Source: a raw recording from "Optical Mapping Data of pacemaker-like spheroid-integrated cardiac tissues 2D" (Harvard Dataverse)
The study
Engineered neonatal rat ventricular cardiomyocyte tissues (the sink) are joined to pacemaker-like spheroids (the source) and filmed by calcium optical mapping. Four 2D recordings cover different source/sink pairings, with wild-type/wild-type as control.

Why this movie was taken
It is the pairing of an HCN4 + KirAAA source with a wild-type sink. KirAAA is presumably dominant-negative Kir2.1. The field holds two rectangular sheets, one above the other, each with a neck and round pad at right (inferred spheroid site); one condition is given for the whole field. Left: raw fluorescence, gamma 0.8. Right: dF/F of the same field, black 0 to white 0.22, brighter meaning higher calcium. The indicator and pixel size are unknown. The excerpt covers 15 to 27 s of a 30 s, 200 Hz recording: 600 frames, 20 ms apart, each averaging 4 camera frames (a file check found only about 300 distinct). No stimulus is recorded; the tissue is inferred to be unpaced. dF/F uses spatial smoothing and a running 3 s 10th-percentile baseline. There is no motion correction, so movement can alter dF/F at edges; glow outside the tissue is probably scattered light.

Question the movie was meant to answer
With this source/sink pairing, does calcium activity occur in each sheet and its pad, and if so, with what timing and spatial pattern?

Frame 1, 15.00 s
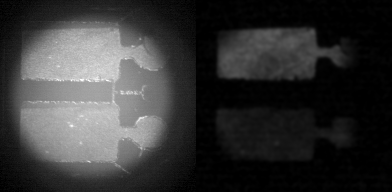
Each tissue is a sheet of coupled neonatal rat ventricular cardiomyocytes, the sink, joined through a narrow neck to a round pad where the pacemaker-like spheroid presumably sits. In such cells an action potential opens L-type calcium channels, ryanodine receptors release stored calcium, and SERCA and Na/Ca exchange then clear it, while gap junctions pass the excitation on. HCN4 should supply the source with a depolarising current, and KirAAA, if it suppresses Kir2.1, should weaken the potassium current that holds cells at rest. The few source cells must still charge a large wild-type sheet through the neck. The recording asks whether pad and sheet fire together, and which leads. Neonatal myocytes can also beat spontaneously, so activity alone would not prove that the pad drives it.

The two tissues are now in different calcium states. Cells across the upper sheet, neck and visible pad hold moderately raised calcium, mottled but without a sharp wavefront, which fits a transient that has already spread and is probably decaying, though one frame cannot give its direction. The lower tissue is close to its baseline, with its pad marginally above its sheet. The sheets are therefore out of phase at this instant, as expected if they are electrically separate.

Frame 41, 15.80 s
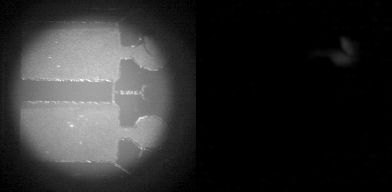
The upper tissue has finished one beat and is starting the next from its pad. Its sheet, neck and pad lose calcium together, falling quickly at first and then more slowly to baseline by about 15.6 s. This confirms that the first frame caught a decaying transient, and the nearly uniform fall fits each cell clearing its own calcium through SERCA and Na/Ca exchange. The lower tissue also fades to baseline, so its weak signal was probably the tail of an earlier beat.

By 15.80 s calcium has risen in the upper pad and, more faintly, along the neck to the sheet's edge, while the sheet is still at rest. This order supports excitation starting in or near the pad and travelling toward the sheet, probably from the spheroid, although the frames cannot identify the initiating cells or show that HCN4 current drives them. Where the neck opens into the sheet, few cells must depolarise many; whether they succeed is not yet visible. The lower pad stays silent, so the two tissues are keeping separate time.

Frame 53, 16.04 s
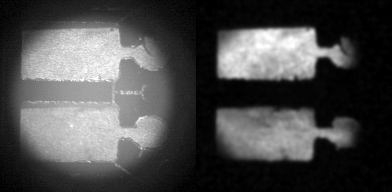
The source-to-sink handoff now succeeds in both tissues. In the upper one, the excitation entering from the neck captures the whole sheet within about 40 ms. At 15.84 s cells near the neck hold more calcium than those at the far end, and by 15.88 s this gradient has mostly gone. So fast a spread fits action potentials passing through gap junctions, each triggering local calcium release, rather than calcium diffusing. Calcium then stays high to 16.04 s, probably because release and entry still balance removal, though slow indicator kinetics could prolong it.

The lower tissue repeats the sequence about 0.2 s later. Its pad brightens barely and diffusely by 15.96 s, then the neck and a fan of adjoining sheet follow at 16.00 s, and the whole sheet is active by 16.04 s. The faint early pad signal may be a small group of source cells firing before the rest. The wave enters from its own neck, not from the side facing the other sheet, which supports separate pacemaking. It does not identify HCN4 as the cause.

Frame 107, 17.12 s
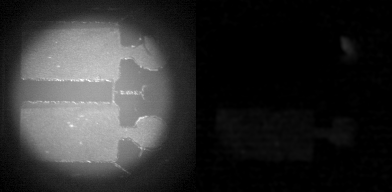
The upper tissue has completed its calcium transient, and its pad is beginning to activate again before the sheet. Sheet and neck lose about half their signal between 16.04 and 16.22 s, then fade more slowly to baseline by 16.94 s. At 17.12 s calcium rises only in the outer part of the pad, which sharpens the probable origin to cells far from the neck. This second pad-first onset comes about 1.3 s after the first, consistent with a repeating pacemaker. HCN4 current opposed by little Kir2.1 current could produce the diastolic depolarisation, but calcium does not report voltage, and local contraction could contribute to the signal. Whether this activity will reach the sheet is not yet visible.

The lower tissue brightens further by 16.22 s, then clears with a similar fast-then-slow decline. It lags the upper one and keeps a faint residue at 17.12 s. Its slightly brighter pad probably reflects slower clearance, since no new rise is evident there.

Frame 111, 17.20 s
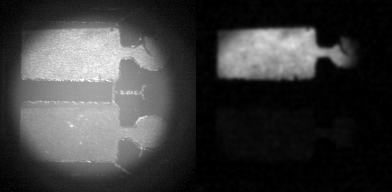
The pad-first activity at 17.12 s does capture the upper sheet, so the source has driven its sink on two consecutive beats by the same route. Calcium rises through the rest of the pad and the neck and fans into the adjoining sheet by 17.14 s. It covers most of the sheet by 17.16 s and nearly all of it by 17.18 s, with the far corner last. This rounded spread supports excitation leaving the neck and being regenerated by each coupled myocyte. The neck causes no delay visible at 20 ms sampling, so source current is evidently sufficient for the sheet's load.

From 17.18 to 17.20 s the sheet mainly brightens in place, probably as calcium release continues and the indicator catches up. The outer pad fires first yet stays dimmer than the sheet. Its cells may release less calcium, but background fluorescence from a thick spheroid or weak edge illumination could also lower dF/F.

The lower tissue keeps clearing calcium and is not recruited, which again supports independent pacing.

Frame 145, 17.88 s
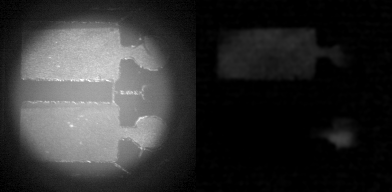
The lower tissue is starting its own next beat, and its pad clearly fires before its sheet. The pad is at baseline through 17.76 s. By 17.88 s its calcium is up, most strongly in the half facing away from the upper tissue and tapering into the neck, while the sheet is still at rest. The barely visible pad signal of the previous beat is thus backed by a plain one, although the exact starting cells are not resolved. About 1.9 s separates these onsets, against 1.3 s in the upper tissue, and the lag behind the upper pad has grown from about 0.2 to 0.75 s. That drifting phase argues strongly for two separate pacemakers, with the lower one probably depolarising more slowly in diastole.

The upper sheet reaches its peak by about 17.32 s, holds most of it to 17.42 s, then loses calcium quickly to 17.54 s and more slowly afterwards. The mottling largely persists as the sheet fades, so local differences probably reflect release amplitude or dye signal more than a travelling recovery front.

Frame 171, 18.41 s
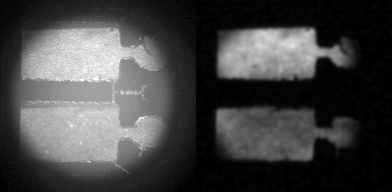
The lower source captures its sheet, then the upper source starts and captures a third beat. The lower wave passes the neck and enters the sheet at 17.90 s and has reached the far end by 17.94 s, so the pad activity at 17.88 s was conducted. Calcium climbs slightly until about 18.1 s, stays near its peak to 18.15 s, then drops to roughly half by 18.41 s, probably as release and entry end and SERCA and Na/Ca exchange dominate.

The upper tissue has cleared almost all its calcium by 18.15 s and has probably recovered its excitability, yet it stays quiet beside a fully active neighbour. This is stronger evidence against coupling than the earlier phase difference. Its pad begins to rise at its outer edge by 18.31 s and more widely by 18.33 s while its sheet rests, and by 18.41 s the whole sheet is active. The interval is about 1.19 s, shorter than the preceding 1.34 s, so the source may be speeding up or may simply vary from beat to beat. HCN4's contribution remains untested here.

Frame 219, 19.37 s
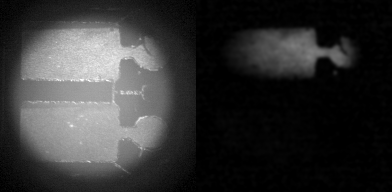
The upper tissue completes its third transient and begins a fourth, again with excitation leaving the neck to capture the sheet. Calcium is higher at 18.57 s than at 18.41 s, then falls through 19.05 s to a diastolic minimum near 19.2–19.3 s. The outer part of the pad rises alone at 19.31 s, the rest of the pad follows by 19.33 s, and the wave reaches the near-neck sheet by 19.35 s. At 19.37 s calcium falls off in a gradient toward the far end, where cells are still at rest. The source therefore leads its sink again.

The sheet's activations are now about 1.3, 1.2 and 1.0 s apart, a shortening rhythm. Faster diastolic depolarisation in the source could explain this, as could ordinary beat-to-beat variability; three intervals cannot separate them. Raw fluorescence between beats is now about 4–6% above its level before the first beat, although the running baseline sets dF/F to zero there, so a little calcium may be left over at each shorter diastole.

The lower tissue clears its calcium to baseline more gradually, with a faint residue until 19.21 s, and stays silent at 19.37 s beside its firing neighbour, consistent with its slower pacing.

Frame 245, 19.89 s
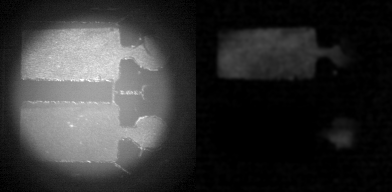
The lower source fires its third pad-first beat while the upper tissue clears its fourth. Lower pad cells are at rest at 19.81 s; by 19.89 s calcium has risen, again most strongly in the half facing away from the upper tissue and tapering toward the neck. This repeat of the 17.88 s pattern suggests a stable site of early activation, although uneven spheroid thickness or dye could also favour that half. The sheet is not yet recruited.

The lower pad's intervals are about 1.9 and 2.0 s, steadier than the upper tissue's shortening ones. The upper tissue fired once during the first and twice during the second, so no fixed ratio links them, further evidence for separate pacing.

The upper wave captures its whole sheet by 19.45 s. Calcium stays near peak to 19.55 s, eases by 19.63 s, then falls steeply through 19.81 s before slowing. The outer pad is almost at baseline at 19.89 s while the sheet keeps a residue, probably because it fired earlier and produced a smaller signal.

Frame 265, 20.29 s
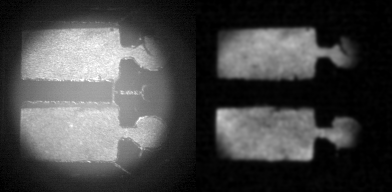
The lower source captures its third sheet beat, then the upper source starts a fifth. By 19.95 s lower cells near the neck hold more calcium than those at the far end, which catch up by 20.03 s, so excitation again spreads from neck to far end. Calcium stays near peak to 20.15 s and is falling by 20.29 s. The pad half facing the upper tissue stays dimmer throughout, but even when each half is scaled to its own peak the other half rises several milliseconds earlier. That modest lead, shorter than one frame, supports an early site there.

The upper tissue rests at its diastolic minimum at 20.15 s beside its active neighbour. Its outer pad starts by 20.19–20.21 s; by 20.23 s pad, neck and adjoining sheet have activated, and by 20.29 s the whole sheet.

Upper activations are now about 1.3, 1.2, 1.0 and 0.9 s apart. Three successive shortenings favour true acceleration over random variability. Raw fluorescence between beats has climbed to about 7–10% above its first resting level across the sheet, and 5–6% in the pad, which fits diastolic calcium building up as the rate rises. In the source this load could drive Na/Ca exchange and steepen diastolic depolarisation, but it could equally be a consequence of the faster rate.

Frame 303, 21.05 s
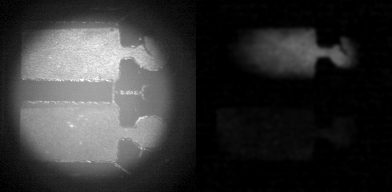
The upper source fires a sixth beat, and its excitation is caught crossing the sheet. At 21.05 s a rounded front has left the neck, with calcium highest beside it and the far end still at rest. Conduction therefore still succeeds at the shorter interval, now about 0.8 s. The rate is still rising but in smaller steps, suggesting the source is nearing a new rate.

The fifth upper transient peaks near 20.41 s, falls steeply to 20.67 s, then more slowly to a minimum by 20.93 s, with the last trace at the far end, which activated last. dF/F reaches zero sooner after onset than on the first beats, but this does not show faster clearance: raw fluorescence is still about 10% above its first resting level in near and middle sheet and nearly 14% at the far end. The running baseline has risen with it. Calcium now starts to fall earlier in the beat while its steepest rate of fall is unchanged, so release and entry probably end sooner and the next beat arrives before SERCA and Na/Ca exchange have finished.

The lower tissue drops early, then clears slowly, keeping a faint residue and staying unrecruited, consistent with its longer cycle.

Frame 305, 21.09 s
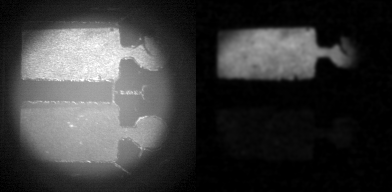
The sixth upper beat completes its capture of the sheet, so the sink still follows its source one-to-one at the shorter cycle of about 0.8 s. Far-end myocytes, at rest at 21.05 s, have already gained much of their calcium by 21.07 s. Crossing from the neck side to the far end takes about 28 ms, against 22 ms on the second beat, so conduction is at most slightly slower. Sodium channels and gap-junction coupling have probably recovered well enough between beats.

By 21.09 s calcium rises further across the sheet with little change in pattern, probably as release continues and the indicator catches up. The far corner facing away from the lower tissue looks dark, but scaled to its own peak it fires with its neighbours; weak illumination probably lowers its dF/F. The far corner facing the lower tissue activates about 5 ms later, as expected near the end of a wave that leads along the midline.

The lower tissue keeps fading slightly and is not recruited.

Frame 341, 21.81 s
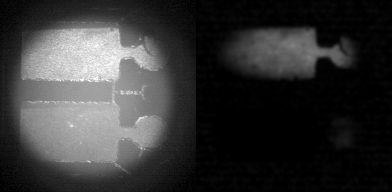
The upper source drives a seventh beat across its sheet just as the lower pad starts its fourth. Upper calcium peaks near 21.2 s, has begun falling by 21.33 s, drops steeply to 21.45 s and is near its diastolic minimum by 21.69 s. The near-neck half dims first and the last trace is at the far end, so recovery roughly follows activation order. By 21.81 s a new front has crossed most of the sheet, about 0.75 s after the last, so the rate is levelling off, as suspected. Little diastole remains: raw fluorescence before this beat is still about 13% above its first resting level in the sheet and 17% at the far end, hidden by the running baseline. The myocytes still recover enough to conduct, although crossing the sheet now takes about 35 ms instead of 22 ms. Incomplete recovery of sodium current is a likely reason.

Lower pad cells are active at 21.81 s while their sheet, though nearer the firing upper sheet, stays dark, so scattered light is an unlikely explanation. Their intervals are 1.9, 2.0 and 1.9 s, spanning one, two and three upper beats, so this near-coincidence is probably chance.

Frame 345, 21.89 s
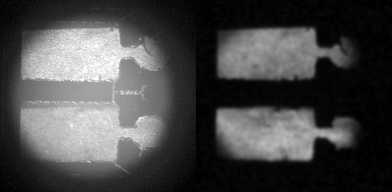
The lower source now captures its sheet for the fourth beat, and this time the whole handoff is resolved. From the faint pad activity at 21.81 s, calcium rises through the neck and just enters the sheet by 21.83 s. It spreads over the near-neck half by 21.85 s and reaches most far-end myocytes by 21.87 s. The neck adds no delay longer than about 20 ms, so the source's current again meets the sheet's load. The side facing the fully active upper sheet is not recruited early, more evidence against coupling across the gap.

By 21.89 s lower calcium climbs further in place, probably through continuing release and indicator lag. The far corner facing away from the upper tissue stays dark, probably because illumination is weak there.

The upper sheet completes its seventh capture by 21.83 s, then nearly plateaus at a lower dF/F than its neighbour. This does not mean its calcium peaks lower: measured from its first resting level, raw fluorescence in the middle of the sheet peaks about 42% up, higher than on the first beat. The rise is small because it starts from a raised diastolic level. Incomplete store refilling or an indicator nearing saturation could also limit it.

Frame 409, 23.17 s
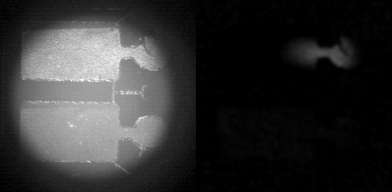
The upper source is still accelerating, though by less each time, and its sheet still follows every beat. The eighth wave has nearly crossed the sheet at 22.53 s, with far-end myocytes still catching up. By 23.17 s the ninth has filled pad and neck and fans into the adjoining sheet, while the rest is at its diastolic minimum. These beats come about 0.70 and then 0.68 s after their predecessors, so the rate is levelling off. The leading site also moves: the outer oval of the pad, which led the rest by about 20 ms or more up to the seventh beat, now fires no earlier than the main body of the pad. Cells there have probably become equally fast pacemakers, though the oval's signal is dim. Crossing the sheet now takes about 40–45 ms, near twice the early value. Between beats raw fluorescence falls only to about 16–22% above its first resting level, so diastolic calcium is probably raised throughout the sheet.

The lower sheet climbs well beyond its 21.89 s level by 22.11 s, falls to roughly half by 22.31 s and slowly reaches near-baseline by 23.17 s. Its clearing cells are not re-excited when the upper sheet fires its eighth beat, again favouring separate pacing, although residual refractoriness could contribute early on.

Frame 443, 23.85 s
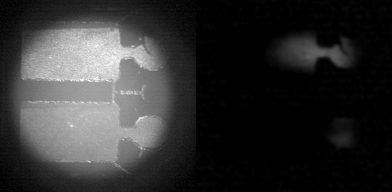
The upper source has launched a tenth beat, while the lower pad starts its fifth. The upper wave is less than halfway across the sheet, only a little beyond where the ninth stood at 23.17 s, so the cycle is about 0.67 s, essentially unchanged from the last. The source has probably stopped accelerating for now. The ninth beat had captured the sheet by 23.29 s, dimmed slightly by 23.39 s, dropped steeply by 23.51 s and left only a trace in dF/F, mainly toward the far end, by 23.73 s. The sink nevertheless keeps much of its calcium signal: raw fluorescence before the tenth beat is about 17% above its first resting level in near and middle sheet and 23% at the far end, some 40% of the peak rise, while the lower sheet and the empty gap have dimmed slightly. In rat ventricular myocytes, faster stimulation likewise raises diastolic calcium and lowers transient amplitude (PMC5556151).

Lower pad cells raise calcium, again more strongly in the half facing away from the upper tissue, while their sheet rests. Their dark state during the brighter ninth upper beat argues against scattered light. Their interval is about 2.0 s, three upper cycles, so the near-coincidence of 21.81 s recurs. Weak interaction cannot be excluded, but the lower rhythm stayed near 1.9–2.0 s while the upper accelerated, which still favours chance.

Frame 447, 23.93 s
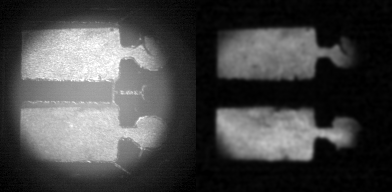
Both sources now capture their own sheets, giving near-simultaneous activity without evidence of a shared wave. The upper tenth beat reaches most far-end myocytes by 23.89 s and fills the sheet by 23.91 s. It takes about 45 ms to cross from neck side to far end, twice as long as on the first beats, so conduction has slowed at the roughly 0.67 s cycle but capture holds. Sodium channels recovering for less time, perhaps from a less negative resting potential, could explain this. The lower wave passes through its neck and just enters the sheet at 23.87 s, spreads over the near-neck half by 23.89 s and reaches the far end by 23.91 s. Its crossing still takes about 25 ms, as on every earlier lower beat. Lower cells facing the active upper sheet but far from their neck are still among the last to activate, arguing against excitation jumping the gap.

The lower tissue again trails, but by about 30 ms instead of about 55 ms two seconds ago. The offset is drifting, which fits independent pacemakers better than a fixed interaction, though two beats cannot exclude one.

By 23.93 s upper dF/F has almost levelled off while lower dF/F still climbs and is already brighter. The upper sheet's rise is smaller mainly because it starts from raised diastolic fluorescence, possibly with incomplete store refilling as well.

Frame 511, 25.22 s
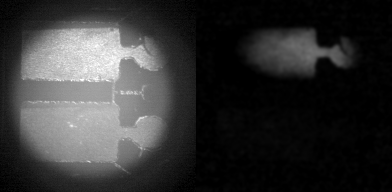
The upper source has settled at about 0.68 s per beat, and its sheet still follows one-to-one. In the eleventh beat calcium rises first in the main body of the pad at 24.48 s, a frame before its outer oval, then passes the neck and enters the sheet by 24.52 s and fills it by about 24.58 s. The leading site has thus moved from the oval that led the early beats. At 25.22 s the twelfth beat is crossing. Two cycles span about 1.35 s, supporting the view that acceleration had stopped. The twelfth front is convex, leading along the sheet's midline and lagging at both long edges, as expected when excitation spreads from the narrow neck. Between beats dF/F falls to a trace by 24.36 s and again by 25.00 s, but raw fluorescence ahead of the front stays about 17% above its first resting level, and 22% at the far end. These myocytes are probably re-excited before they have cleared their calcium fully.

The lower transient peaks near 24.16 s, falls to about half by 24.36 s and reaches near-baseline only by 25.22 s. Its myocytes stay quiet through both upper beats. By the second, 1.35 s after their own activation, residual refractoriness is an unlikely explanation, again favouring independent pacing.

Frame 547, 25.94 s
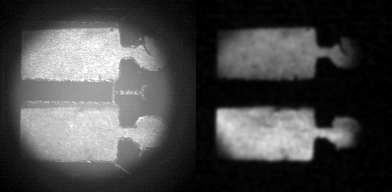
The lower source now fires ahead of the upper one, reversing the order of the last two near-coincidences. At 25.82 s its excitation has passed through pad and neck and is fanning into the sheet, while every visible part of the upper tissue, pad included, is at rest. The upper pad follows at 25.84 s, in both its outer oval and its main body. Its wave enters the sheet at 25.88 s and captures it by 25.94 s, the thirteenth beat. An upper tissue that triggered its neighbour should have led again, so this weakens the interaction I left open. The lower beat probably did not trigger the upper either, because the upper wave arrives about when its 0.68 s cycle predicts. Three such cycles slightly exceed the lower interval of about 1.95 s, so two steady, independent pacemakers would drift in this way.

Upper myocytes still hold about three quarters of the signal at 25.46 s, drop steeply by 25.58 s and reach the diastolic minimum by 25.82 s, recovering enough to be re-excited. Raw fluorescence is then still about 16% above its first resting level, so clearance is incomplete. Lower dF/F again exceeds upper dF/F, largely because the upper transient rises from that raised level.

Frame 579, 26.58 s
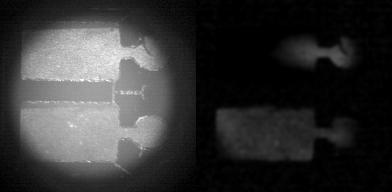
The two sheets, activated almost together, now lose their calcium signal on different schedules. Both are near peak at 26.04 s and falling by 26.16 s. By 26.26 s the upper sheet has lost most of its dF/F while the lower keeps more than half; by 26.48 s the upper shows only a trace at its far, last-activated end. The upper transient begins to fall about 0.22 s after onset, against 0.32 s early in the recording and in the lower sheet. Its steepest rate of fall, however, is the same as on the first beat, and its signal needs longer, not less time, to fall halfway back to the first resting level. Faster pacing has thus probably shortened the action potential and the release phase, as is known in other cardiomyocytes, without visibly faster removal. Diastolic raw fluorescence remains about 15–16% raised, so the apparent return to baseline comes from the running baseline.

At 26.58 s the upper source's fourteenth beat has crossed pad and neck, and its convex front has entered the near half of the sheet. The last two cycles last about 0.69 s each, so the rhythm is steady or very slightly slower, with one-to-one capture. Lower cells continue to clear without re-excitation, again consistent with separate pacing.

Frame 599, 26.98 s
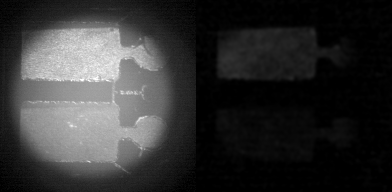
The upper sink completes its fourteenth capture and its transient ends early again, so the source still drives it one-to-one at about 0.69 s as the excerpt ends. The whole sheet is active by 26.64 s and its calcium stays near peak to 26.78 s, eases by 26.84 s, then drops steeply by 26.92 s. This plateau-then-fall probably marks the point where repolarisation ends calcium entry and release, leaving SERCA and Na/Ca exchange to dominate. The far end again keeps slightly more calcium during the fall, as expected where activation came last.

About 0.4 s after onset, upper myocytes keep roughly a quarter of their dF/F, whereas lower ones kept about 60% at the same age. The upper signal is measured from a raised diastolic level, with raw fluorescence at 26.98 s still about 25% or more above its first rest, so this contrast reflects an earlier start of the fall and a shifted baseline more than faster removal. The lower sheet fades to a faint residue without re-excitation, its pad slightly brighter.

Across the excerpt, both pads and sheets are active, each sheet is captured through its own neck, and the rhythms remain separate. HCN4's role would need comparison with the wild-type control.

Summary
Each tissue works as a source-sink circuit: excitation starts in the pad, passes through the neck and is regenerated by coupled myocytes, each releasing and then clearing its own calcium. The upper tissue began with a decaying transient, then activated 14 times from 15.80 s. The lower activated six times from about 15.96 s. Waves crossed each sheet within tens of milliseconds and never visibly jumped the gap. The upper source accelerated from about 1.34 s per beat to about 0.67 s by 23.85 s, in steps that shrank, then held near 0.68–0.69 s, and its sink followed every beat. The lower source stayed at 1.9–2.0 s. Their relative phase drifted: the upper led by about 55 ms at 21.8 s and 30 ms at 23.85 s, but the lower led by about 60 ms at 25.8 s. This favours two independent pacemakers. As the upper rate rose, three things changed in its sheet. Crossing from neck side to far end slowed from about 22 to 40–45 ms, while the lower sheet stayed near 25 ms. Transients began to fall sooner. Raw fluorescence between beats climbed to about 17–23% above its first resting level. The earlier return of dF/F to zero is therefore not faster clearance; the steepest rate of fall did not change.

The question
The movie clearly answers whether and when calcium activity occurs: both sheets and both pads are active, and each sheet is captured through its own neck. The pad leads the sheet on all 14 upper and all six lower beats, by about 14 to 35 ms above and 10 to 20 ms below, and spread then runs from neck to far end. In the upper pad an outer oval, bounded by a dark seam, leads through the seventh beat; from the eighth the main pad body fires as early or earlier. In the lower pad the half facing away from the upper tissue slightly leads. In the wild-type/wild-type recording the upper sheet beats only four times, 2.3–3.5 s apart, with activity first seen in the sheet rather than the pad, and the lower sheet beats once. The HCN4 source with a wild-type sink is pad-first at about 0.54–0.6 s. Pad-led, faster pacing therefore goes with the modified source, but one field per condition cannot prove it. The spheroid itself and the separate roles of HCN4 and KirAAA are not identified.

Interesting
The upper source roughly doubled its rate while its neighbour, under the same listed condition, stayed steady, and its leading site shifted within the pad as it sped up. Its pacemaker may be warming up or responding to calcium load. The acceleration is certain, its cause unknown. Longer recordings with HCN block (ivabradine) or Na/Ca exchange inhibition would help.

Diastolic calcium probably accumulates in the upper tissue, hidden in dF/F by the running baseline. The raw rise builds beat by beat, eases slightly as the last cycles lengthen, and is absent from the lower sheet and the gap, which dim by about 2%. The sheet hardly moves, so motion is an unlikely cause; a focus change is not fully excluded. Rat ventricular myocytes paced faster also raise diastolic calcium (PMC5556151). Ratiometric imaging with a contraction blocker would test this.

Late upper transients rose less than early ones, by roughly 30% in raw fluorescence, yet their peaks were higher. Raised diastolic calcium, incomplete store refilling and indicator saturation are all plausible, as is a shorter action potential for the earlier fall. The slower conduction suggests incomplete sodium-current recovery or a less negative resting potential. Pacing both sheets at matched rates, with voltage imaging and caffeine-measured store content, would separate these.

